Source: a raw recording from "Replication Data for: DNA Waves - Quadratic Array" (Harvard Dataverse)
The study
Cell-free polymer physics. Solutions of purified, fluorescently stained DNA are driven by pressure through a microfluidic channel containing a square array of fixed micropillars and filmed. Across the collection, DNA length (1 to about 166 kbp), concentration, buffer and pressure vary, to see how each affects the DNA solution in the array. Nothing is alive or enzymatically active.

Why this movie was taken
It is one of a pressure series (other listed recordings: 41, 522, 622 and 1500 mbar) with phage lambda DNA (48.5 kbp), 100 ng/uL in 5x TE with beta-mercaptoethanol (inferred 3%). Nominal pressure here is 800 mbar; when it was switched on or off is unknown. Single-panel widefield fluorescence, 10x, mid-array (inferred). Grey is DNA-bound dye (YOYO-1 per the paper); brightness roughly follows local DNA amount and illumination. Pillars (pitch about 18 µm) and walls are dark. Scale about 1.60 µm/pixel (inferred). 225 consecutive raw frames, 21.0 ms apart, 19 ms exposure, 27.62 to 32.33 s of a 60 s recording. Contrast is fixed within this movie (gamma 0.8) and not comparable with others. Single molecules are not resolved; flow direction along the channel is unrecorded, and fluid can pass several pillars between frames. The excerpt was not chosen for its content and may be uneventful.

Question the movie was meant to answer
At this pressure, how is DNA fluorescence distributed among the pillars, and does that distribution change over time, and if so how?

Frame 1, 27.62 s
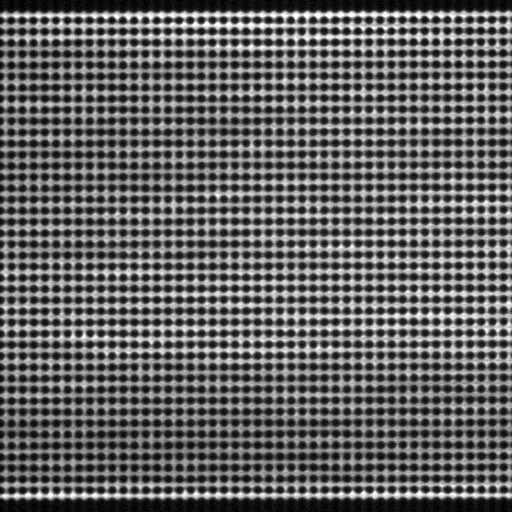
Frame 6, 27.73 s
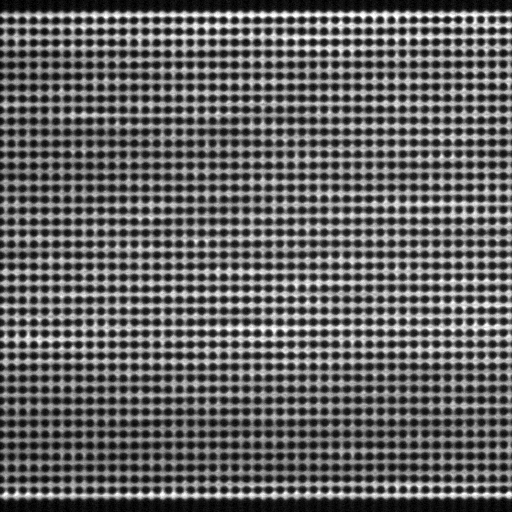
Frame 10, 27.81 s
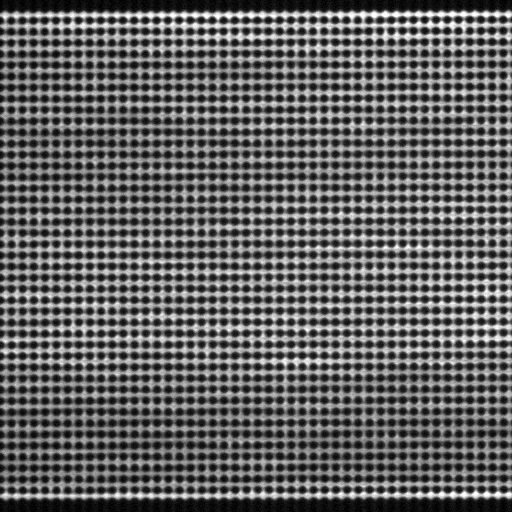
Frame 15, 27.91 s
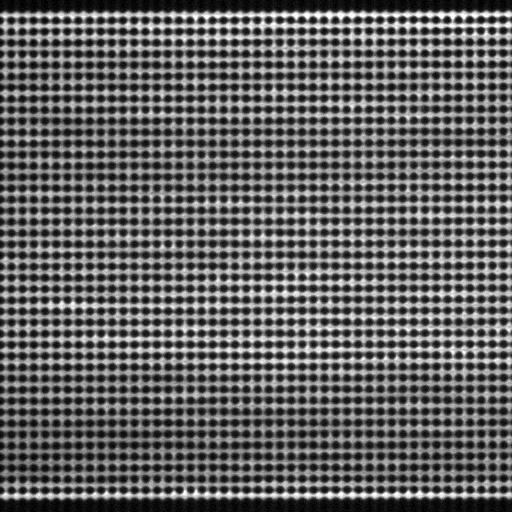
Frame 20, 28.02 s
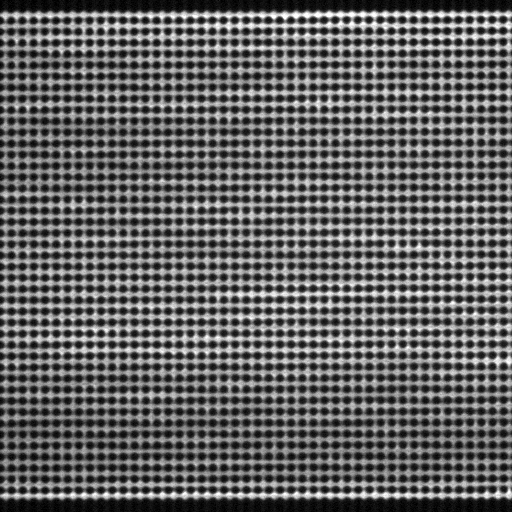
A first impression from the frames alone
The swing is a wave along each row whose crests step against the flow. From the tracking in the notes: about six successive gaps share a side before it changes, downstream gaps switch first, and crests step upstream at about 0.6 mm/s while lane fluid runs downstream at about 8 mm/s. Groups of swings seem to drift slowly downstream, so phase and envelope may travel oppositely. Inference: a backward-type wave would mean the pattern is not simply carried by the fluid; upstream influence could pass through pressure or tension between gaps. Sampling of a faster forward-moving wave seems unlikely because the 0.4 s cycle spans about 19 frames, although the discrete pillar lattice could still disguise the wavelength.

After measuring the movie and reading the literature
DNA swings ripple upstream against the flow
In a fast-flowing DNA solution among tiny pillars, the side-to-side swing of DNA in the gaps ripples upstream in all 41 measured rows at about 0.6 mm/s while the fluid runs downstream at about 7 mm/s, and groups of swings drift downstream.

What is not tested comes first: nothing here shows that influence passes upstream through pressure or tension. That needs velocity or pressure measurements, or an imposed disturbance. Flow reversal and an independent device are also missing.

At 800 mbar, DNA fills bright lanes between pillar rows, and the DNA in each gap between neighbouring pillars leans alternately to the upper and lower lane. The reader claimed that this swing is a wave stepping upstream. I measured the lean in 41 rows by 44 gaps for all 225 frames.

That claim holds. The swing repeats at about 2.55 Hz with a wavelength of about 13 gaps, and crests move left at about 0.58 mm/s. Leftward power dominates in 41 of 41 rows (89-96%); shuffling gaps in time gives about 50%. Lane brightness moves right in 36 of 36 lanes, near 7 mm/s. A standing wave is ruled out. Undoing the display gamma and the normalisation changes nothing, and no projection or averaging of frames was used.

Two disguises were tested. A faster downstream wave seen through frame sampling would have to outrun the lanes by half and would be blurred to 16% contrast. A slow one-pitch pattern would flip phase midway between gaps; it does not, although optical blur softens that test.

The pattern repeats at 622 mbar (41/41 rows), is weaker at 522 (34/41), ambiguous at 1500 (28/41), and absent at 41 mbar. The two mirrored oblique families both step upstream, so this is not a single front crossing sideways.

Wave groups drift the other way. At 800 mbar the amplitude envelope moves downstream in 41/41 rows, about 5 frames over 8 gaps, and frequency falls with wavenumber in 40/41; white noise shows no consistent drift, and simulated waves recover the sign. The speed is poorly known, 0.3-1.4 mm/s, and 1500 mbar is again less clear (29/41).

So the crests are not simply carried by the fluid: seen. Upstream signalling: untested, and weakened, because packets travel downstream. A carried oscillation with advanced downstream phase fits equally well. An elastic origin is inferred from related papers.

The nearest paper I opened, PMC10893274, describes gap switching and synchronised waves in quadratic arrays and cites an upstream elastic wave from a single cylinder. What is left as new is the phase direction along rows and its separation from packet drift. The associated Lab on a Chip paper was not available, so 'not found in print' is provisional.

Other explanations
1. TEMPORAL ALIASING of a faster downstream wave (5%). Needs 12.1 gaps/frame against lanes at 8.1 (800 mbar), 11.3 and 10.7 against 6.0 (622, 522). The 19 ms exposure would cut its contrast to 0.16, requiring rms asymmetry 0.63 for the observed 0.10. Disfavoured; higher frame rate would settle it.

2. LATTICE (spatial) ALIASING of a slow one-pitch downstream pattern (3%). At half pitch lane width stays coherent (0.86) with phase -0.007 cycles; the alias predicts about -0.46. Caveat: optical blur from both neighbouring gaps contributes, and the lane-centre measure was less regular.

3. STANDING WAVE or random direction at 800 mbar: excluded, 94% one-way vs null 0.36-0.69. At 1500 mbar mixed direction is real (28/41).

4. REVERSED FLOW ASSIGNMENT (under 2%): rightward in 36/36 lanes at each of 522, 622, 800 and 1500 mbar.

5. OBLIQUE FRONT swept sideways as sole cause (5%): both lateral families step upstream. The wave is still oblique, so 0.6 mm/s is an along-row trace speed.

6. ENVELOPE DRIFT from advected lane brightness (12%): that would give about 1 frame over 8 gaps, not 5, and df/dk independently agrees. At 1500 mbar the lag is only 2 frames, so leakage is not excluded there.

7. PROCESSING (2%): display gamma, brightness normalisation, filter width and a 4.7 s excerpt do not create it (gamma undone, unnormalised, four bands, two halves). No projection or frame averaging was used.

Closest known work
NEAREST OPENED: PMC10893274 (passages and discussion read): same group, quadratic arrays, lambda DNA at 400 ug/mL; switching between two directions, synchronised gaps, frequency rising with flow. In SPARSE arrays blob shedding cascades DOWNSTREAM. It speculates about counter-propagating waves and cites Qin et al. for an elastic wave propagating upstream from a cylinder. What is left as new: along-row phase direction in the quadratic array and its separation from packet drift, neither of which is in the passages read.

PMC10603618 (opened): triangular pillars; mirrored wave families for circular ones; no upstream phase statement in passages read.

PMC6368571 (opened): elastic-wave speed from cross-correlating cross-stream velocity between two obstacles, speed rising with Wi; different geometry, no backward-type wave in passages read.

PMC9709659 (opened, searched for 'elastic wave' and 'propagat'): nothing on waves found beyond citing Qin et al. 2019.

PMC9611613 (opened): undulating DNA streams in DLD arrays, no direction given.

Qin et al. 2019 (J. Fluid Mech.) not opened; known only through PMC10893274.

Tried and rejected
AGAINST THE READING: 13/41 rows at 1500 mbar and 7/41 at 522 do not favour upstream phase. Envelope lag is not downstream over 8 gaps in 12/41 rows at 1500 (9 zero, 3 upstream) and 5/41 at 522; df/dk is not negative in 9/41 rows at 622, 3/41 at 522, 11/41 at 1500 and 1/41 at 800. The two group-speed estimates differ about fourfold. At 800 mbar the lag-2 lane shift (+146 px) is not twice +90; at 1500 the lane peak is ill-defined (+23 and +146 px).

DISCARDED: first half-pitch test had an indexing error (coherence 0.03 at zero offset), redone in a check, where lane centre was less regular than lane width. Peak-lag correlation over 5-6 gaps jumps by about half a cycle, so speeds come from the spectrum. The unbanded left/right measure mixed in folded lane advection (522 mbar 21/41, 622 38/41, 1500 25/41); the banded one gives 34, 41 and 28.

